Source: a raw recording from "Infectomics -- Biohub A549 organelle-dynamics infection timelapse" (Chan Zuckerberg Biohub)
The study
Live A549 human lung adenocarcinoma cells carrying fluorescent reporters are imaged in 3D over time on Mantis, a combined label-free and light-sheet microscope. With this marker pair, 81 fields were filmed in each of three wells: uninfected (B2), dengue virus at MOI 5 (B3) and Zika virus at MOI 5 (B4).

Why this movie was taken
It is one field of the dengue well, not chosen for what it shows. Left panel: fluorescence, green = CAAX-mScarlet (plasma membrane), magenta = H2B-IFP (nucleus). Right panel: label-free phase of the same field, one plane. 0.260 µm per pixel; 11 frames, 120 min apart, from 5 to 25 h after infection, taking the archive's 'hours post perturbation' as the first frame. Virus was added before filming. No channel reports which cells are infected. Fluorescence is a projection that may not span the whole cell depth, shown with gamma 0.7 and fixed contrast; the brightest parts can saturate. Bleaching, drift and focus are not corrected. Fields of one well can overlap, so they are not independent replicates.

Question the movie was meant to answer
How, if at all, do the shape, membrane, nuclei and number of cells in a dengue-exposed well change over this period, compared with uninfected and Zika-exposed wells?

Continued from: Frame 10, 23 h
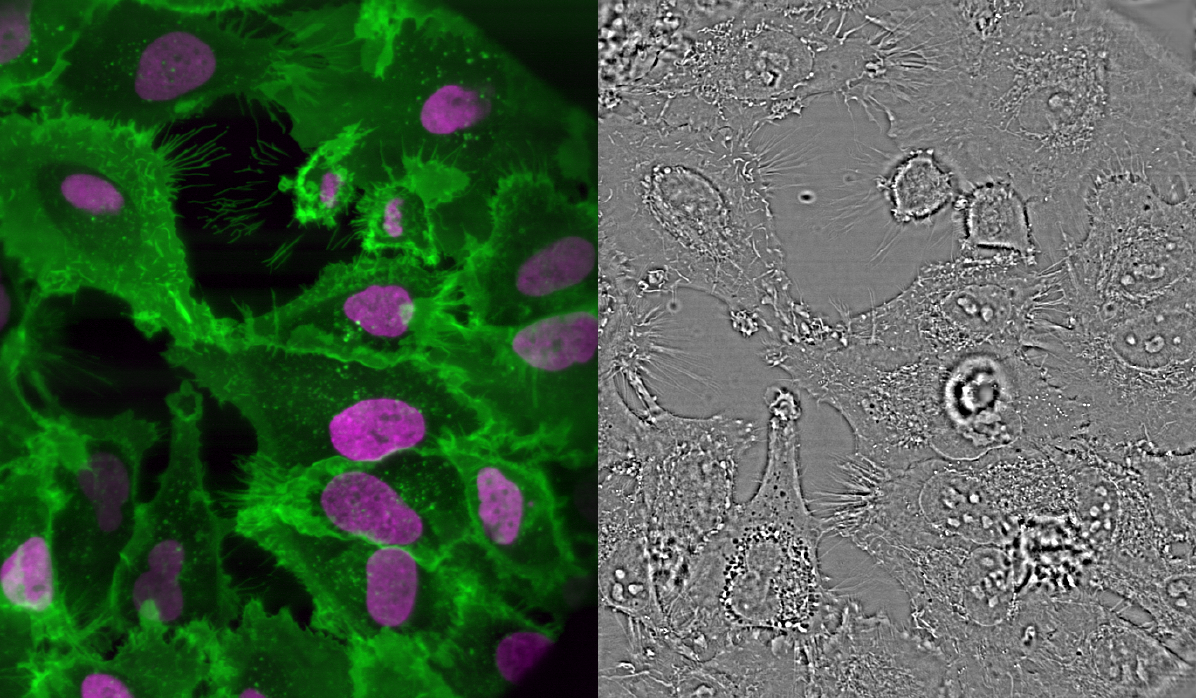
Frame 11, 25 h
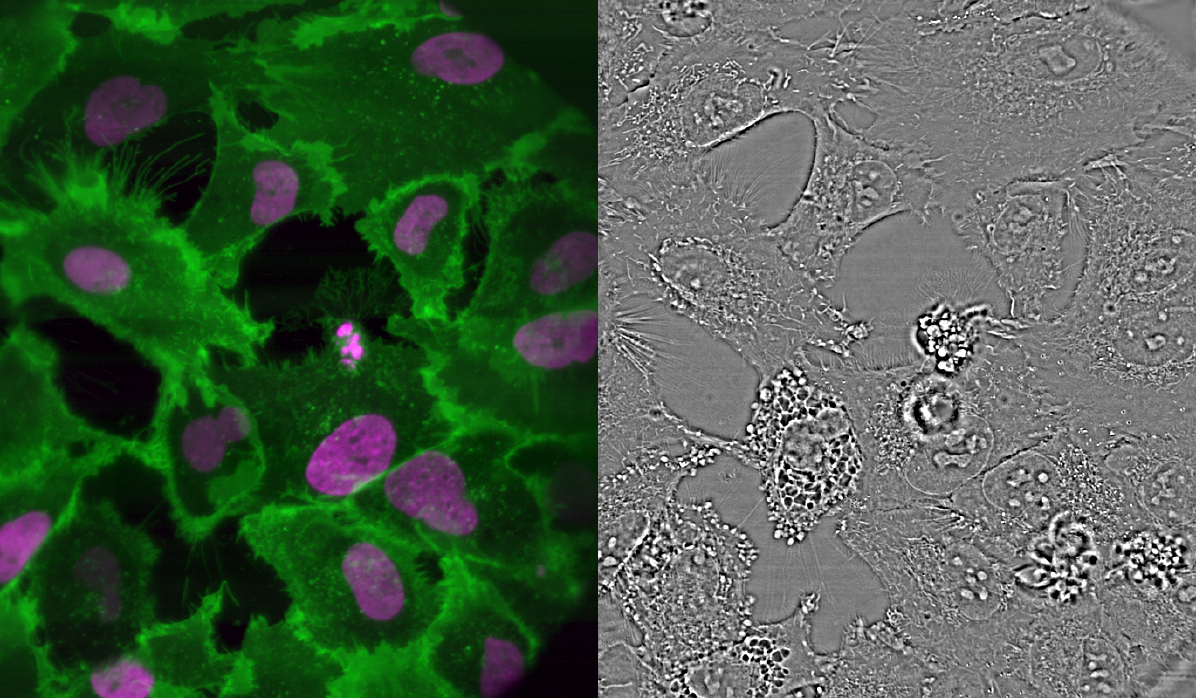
Two more attached cells have died. The small cell to the right of the large central cell, probably by apoptosis, has become a blebbed body with condensed, intensely H2B-labelled chromatin in several clumps, and fine membrane remnants mark substrate it once covered. The brightly labelled cell has probably died too: its nucleus is missing, and a new blebbed mass lies near its place with only tiny H2B-positive specks. The large central cell survives, its nucleus smooth and intact with clear nucleoli, and it spreads its lamella close to the clumped corpse while an older refractile corpse sits over it.

The division is now confirmed: both daughters have flattened, rejoined neighbours and rebuilt interphase nuclei, each bean-shaped.

The granular lower-left cell has crawled about 40 µm into the central gap, its bilobed nucleus now surrounded by large phase-visible compartments. They have grown to about 2.5 µm and remain dark in phase, unlike the bright nucleoli, which favours swollen, fluid-filled vacuoles over lipid droplets; similar ones crowd a cell at the bottom. Swollen ER or endosomes are possible, from infection or stress. Deaths since 17 h fit late dengue injury, but nothing here shows which cells are infected.

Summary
A549 cells build a loose sheet by actin-driven spreading, crawling and adhesion, and local contacts break and reseal as forces shift. From 5 to 15 h the cells closed most gaps without visible division, although one poorly spread cell blebbed and apparently died by 7 h. Several nuclei indented and recovered between 7 and 17 h.

Two attached cells collapsed into blebbed bodies by 19 h, and survivors crawled into their space by 21 h, opening gaps behind them. One cell was in probable anaphase or telophase at 23 h and had two flattened daughters at 25 h.

By 25 h two more attached cells had died: the small cell right of the large central cell, whose corpse held condensed, clumped chromatin as in apoptosis, and, probably, the brightly H2B-labelled cell. The large central cell survived. Vacuole-like compartments had filled some cells from the lower left.

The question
This movie answers partly. Shape and membrane first changed toward spreading and contact (5–15 h), then toward gaps, retraction fibres and blebbing (19–25 h). Most nuclei stayed in interphase with reversible deformation; collapse appeared at 19 and 25 h, division at 23–25 h. Four late deaths, the last of them probable, against one division suggest local loss, but cells cross the field edges, so net number is uncertain.

The controls point the same way. Another dengue field also lost several cells as blebbed corpses from 17 h and held a vacuole-filled cell at 25 h. In three uninfected fields I saw no attached cell collapse like this after 15 h and no such foam; cells divided, and gaps closed or shrank. One Zika field also lacked the foam, though some cells held larger, irregular clear compartments, and cells there were still in mitosis at 23 and 25 h. Light exposure alone is therefore a less likely cause, provided all wells were imaged alike. Infection is unlabelled, there is one well per condition and only a few fields were compared, so a dengue effect is probable, not shown.

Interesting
1. Large compartments crowd a central cell and others at lower left by 25 h, growing from small dark bodies at 23 h. They are dark in phase where nucleoli are bright, so fluid-filled vacuoles, perhaps swollen ER or endosomes, are more likely than lipid droplets. I am sure they are present, but not of their origin. ER, endosome and neutral-lipid markers, with dengue NS3 or dsRNA staining, would separate these.

2. Nuclei deform and recover: the central nucleus was notched at 15 h and smooth at 17 h, and lobed nuclei are also common in uninfected fields. The upper-left crescent at 15 h lost over half its H2B signal and regained much of it, so part of that nucleus probably lay outside the imaged depth. I am confident of the recovery, less so of the forces. Full-depth lamin and actin imaging, with myosin or microtubule inhibitors compared across wells, would test it.

3. Survivors filled the space left by deaths by 21 h, yet the sheet was open again by 25 h. Contacts may weaken late, or too few cells may remain to cover the substrate; mitotic rounding opened at least one gap. I am fairly sure of the gaps, unsure why. E-cadherin imaging, infection staining and laser ablation of single cells in matched-density wells would distinguish these.

